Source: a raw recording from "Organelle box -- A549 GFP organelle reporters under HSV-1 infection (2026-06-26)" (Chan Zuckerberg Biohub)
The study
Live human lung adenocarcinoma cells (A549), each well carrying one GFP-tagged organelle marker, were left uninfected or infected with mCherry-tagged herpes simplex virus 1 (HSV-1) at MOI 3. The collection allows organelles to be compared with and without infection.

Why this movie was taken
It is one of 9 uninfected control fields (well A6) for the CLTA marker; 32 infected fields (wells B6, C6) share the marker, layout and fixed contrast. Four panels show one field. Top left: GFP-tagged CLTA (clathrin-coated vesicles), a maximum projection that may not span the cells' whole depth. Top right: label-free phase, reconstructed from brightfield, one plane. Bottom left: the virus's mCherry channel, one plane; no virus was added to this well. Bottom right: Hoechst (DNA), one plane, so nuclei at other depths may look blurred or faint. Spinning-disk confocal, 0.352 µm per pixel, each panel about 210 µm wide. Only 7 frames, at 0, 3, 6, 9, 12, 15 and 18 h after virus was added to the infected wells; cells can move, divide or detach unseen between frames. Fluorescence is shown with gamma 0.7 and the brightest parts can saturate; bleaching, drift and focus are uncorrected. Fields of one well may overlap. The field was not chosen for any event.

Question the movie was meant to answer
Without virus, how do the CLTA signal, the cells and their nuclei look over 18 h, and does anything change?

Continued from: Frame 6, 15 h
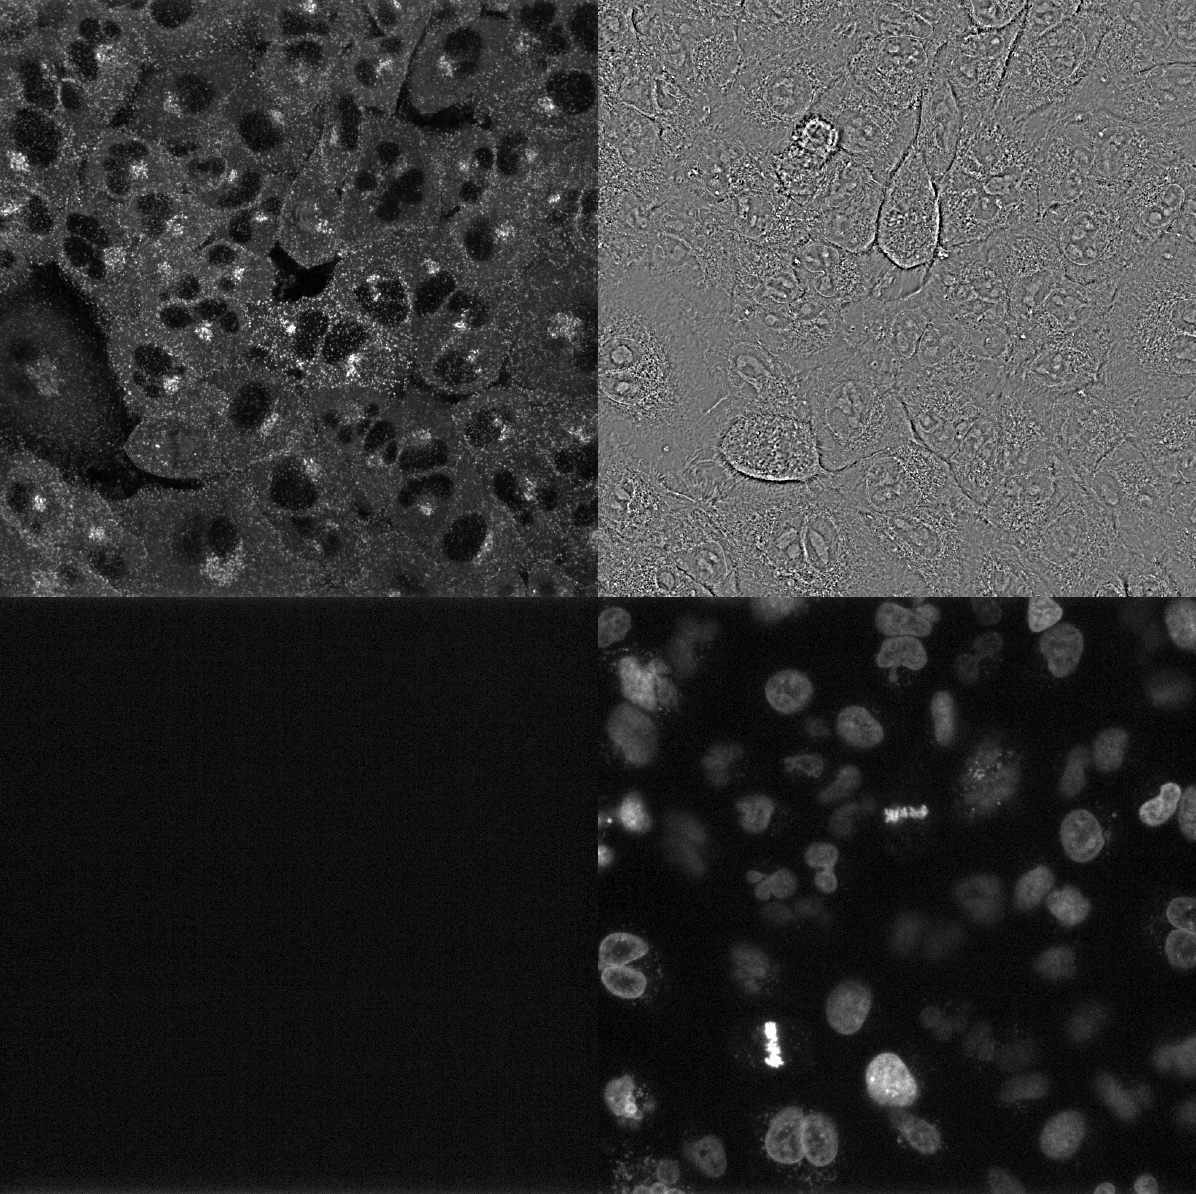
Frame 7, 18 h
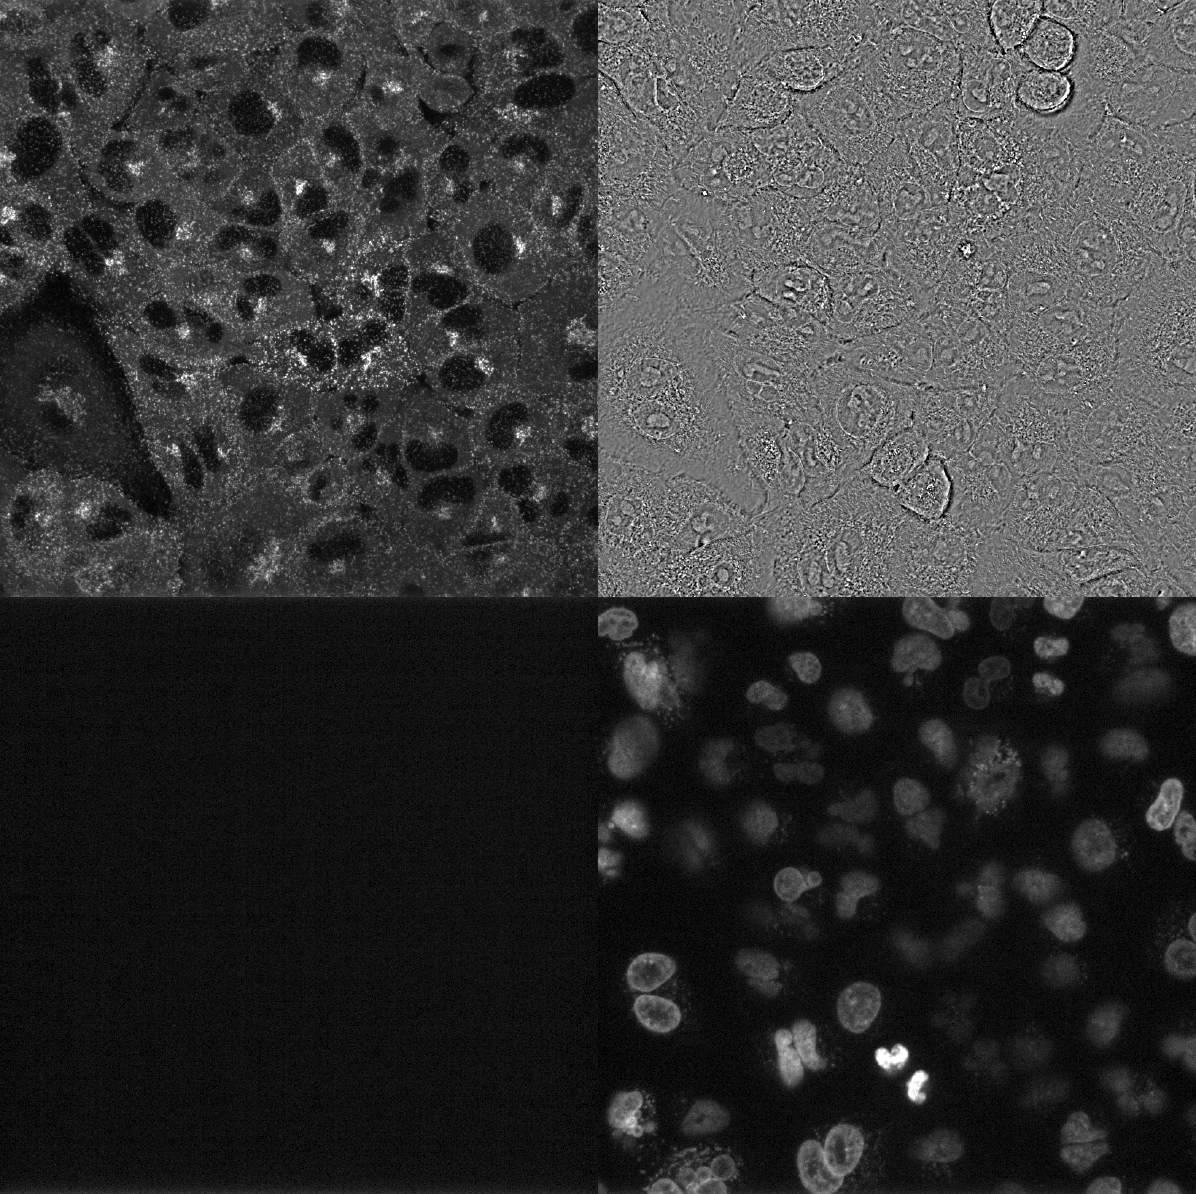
The uninfected cells are completing divisions and respreading. The lower metaphase cell has probably produced the two elongated, parallel nuclei now at its site; their chromatin has decondensed, and CLTA is again excluded from both, consistent with rebuilt nuclear envelopes. Its former interphase partner has apparently divided too: two very bright, crescent-shaped chromatin masses occupy adjoining cells, which fits telophase and cytokinesis better than death.

The upper metaphase cell probably yielded the neighbouring pair there, with bright CLTA nearby, and the CLTA-dark gap beside it has largely closed as cells respread. Three more single nuclei of 15 h have probably become pairs. Near the upper right, two compact nuclei lie in adjoining rounded cells whose CLTA still lacks a cluster. A small pair at the upper left has replaced one large nucleus, and near the lower right two mirror-image half-nuclei face each other across a straight cell border, each with its own CLTA cluster on the outer side.

Elsewhere, CLTA puncta and juxtanuclear clusters persist, as do lobed and multiple nuclei, and mCherry remains empty. Over 18 h, clathrin's interphase organization is therefore broadly stable, while migration, crowding and mitosis explain the clearest changes, a baseline that infected wells must be judged against.

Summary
These uninfected A549 cells use clathrin to sort membrane cargo while they migrate, spread and divide. At 0 h CLTA lay in two pools: scattered puncta, probably coated pits and vesicles, and juxtanuclear clusters, probably trans-Golgi and endosomal coats. From 0 to 9 h the cells moved and flattened into open substrate, using thin lamellae with little detectable CLTA; open substrate fell from about 16% of the field to 7%, 1% and then none detected. Two compact cells elongated and spread by 3 h, while another stayed rounded to 6 h.

One division was probably completed unseen between 6 and 9 h. A metaphase cell appeared at 9 h, prophase-like, metaphase and anaphase cells at 12 h, and two metaphases at 15 h, with further divisions inferred from new nuclear pairs. Most mitotic cells lost the compact CLTA cluster, and probable daughters mostly had one, which fits dispersal and reassembly of the Golgi-region pool; one 15 h metaphase cell had a bright CLTA patch beside its plate. Many cells with lobed or paired nuclei stayed well spread throughout.

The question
The movie answers this partly. Without virus, interphase CLTA keeps its puncta, juxtanuclear clusters and nuclear exclusion in all seven frames, its mean brightness over the cells varies by only about 12%, and mCherry stays empty. The cells change: they spread (0–9 h), crowd together and divide (from 6–9 h on). Nuclei rise from roughly 40 to about 65 in the field, through division and probably also immigration. Widespread death is not seen; the bright chromatin clumps at 9 h were probably an abnormal mitosis, since a nucleus with a CLTA cluster lay there at 12 h, while one refractile, bleb-edged body at 15 h may be a dying cell.

The movie cannot show budding rates, and overlap, focus and bleaching confound brightness. One field also cannot represent the well, and no infected field is compared here.

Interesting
1. The rosette cell stays spread for 18 h. At 12–18 h Hoechst shows a blurred mass with specks, although lobed CLTA-free areas remain. This could be a viable polyploid cell with faulty segregation; I am fairly confident it is not apoptotic. Specks also surround other nuclei and could be micronuclear, mitochondrial or contaminating DNA, or dye in lysosomes. Z-stacks, lamin and mitochondrial stains, and a mycoplasma test would separate these.

2. Two neighbouring cells with unusually bright nuclei (6–9 h) apparently divided within about 3 h of each other (15–18 h). They may be sisters sharing cycle timing and high DNA content or dye retention. Confidence is moderate, because identity was inferred across gaps. Imaging every 10 minutes with lineage tracking and calibrated DNA content would test it.

3. Clathrin may be working on the spindle as well as on vesicles. In one 15 h metaphase cell CLTA is about a tenth brighter on both sides of the plate than in outer cytoplasm, and a metaphase cell in another control field of this well shows a similar pattern. Clathrin is known to stabilise spindle microtubules (PMC13400153). Confidence is moderate; tubulin co-imaging in z-stacks would test it.

4. Recognisable mitotic figures appear here only from 9 h, but other fields of this well hold a metaphase plate and separating chromosome masses at 0 h and a prophase-like nucleus at 3 h. The late start is therefore probably chance rather than a well-wide recovery from plating or dye. Counting mitoses across all nine control fields would settle it.

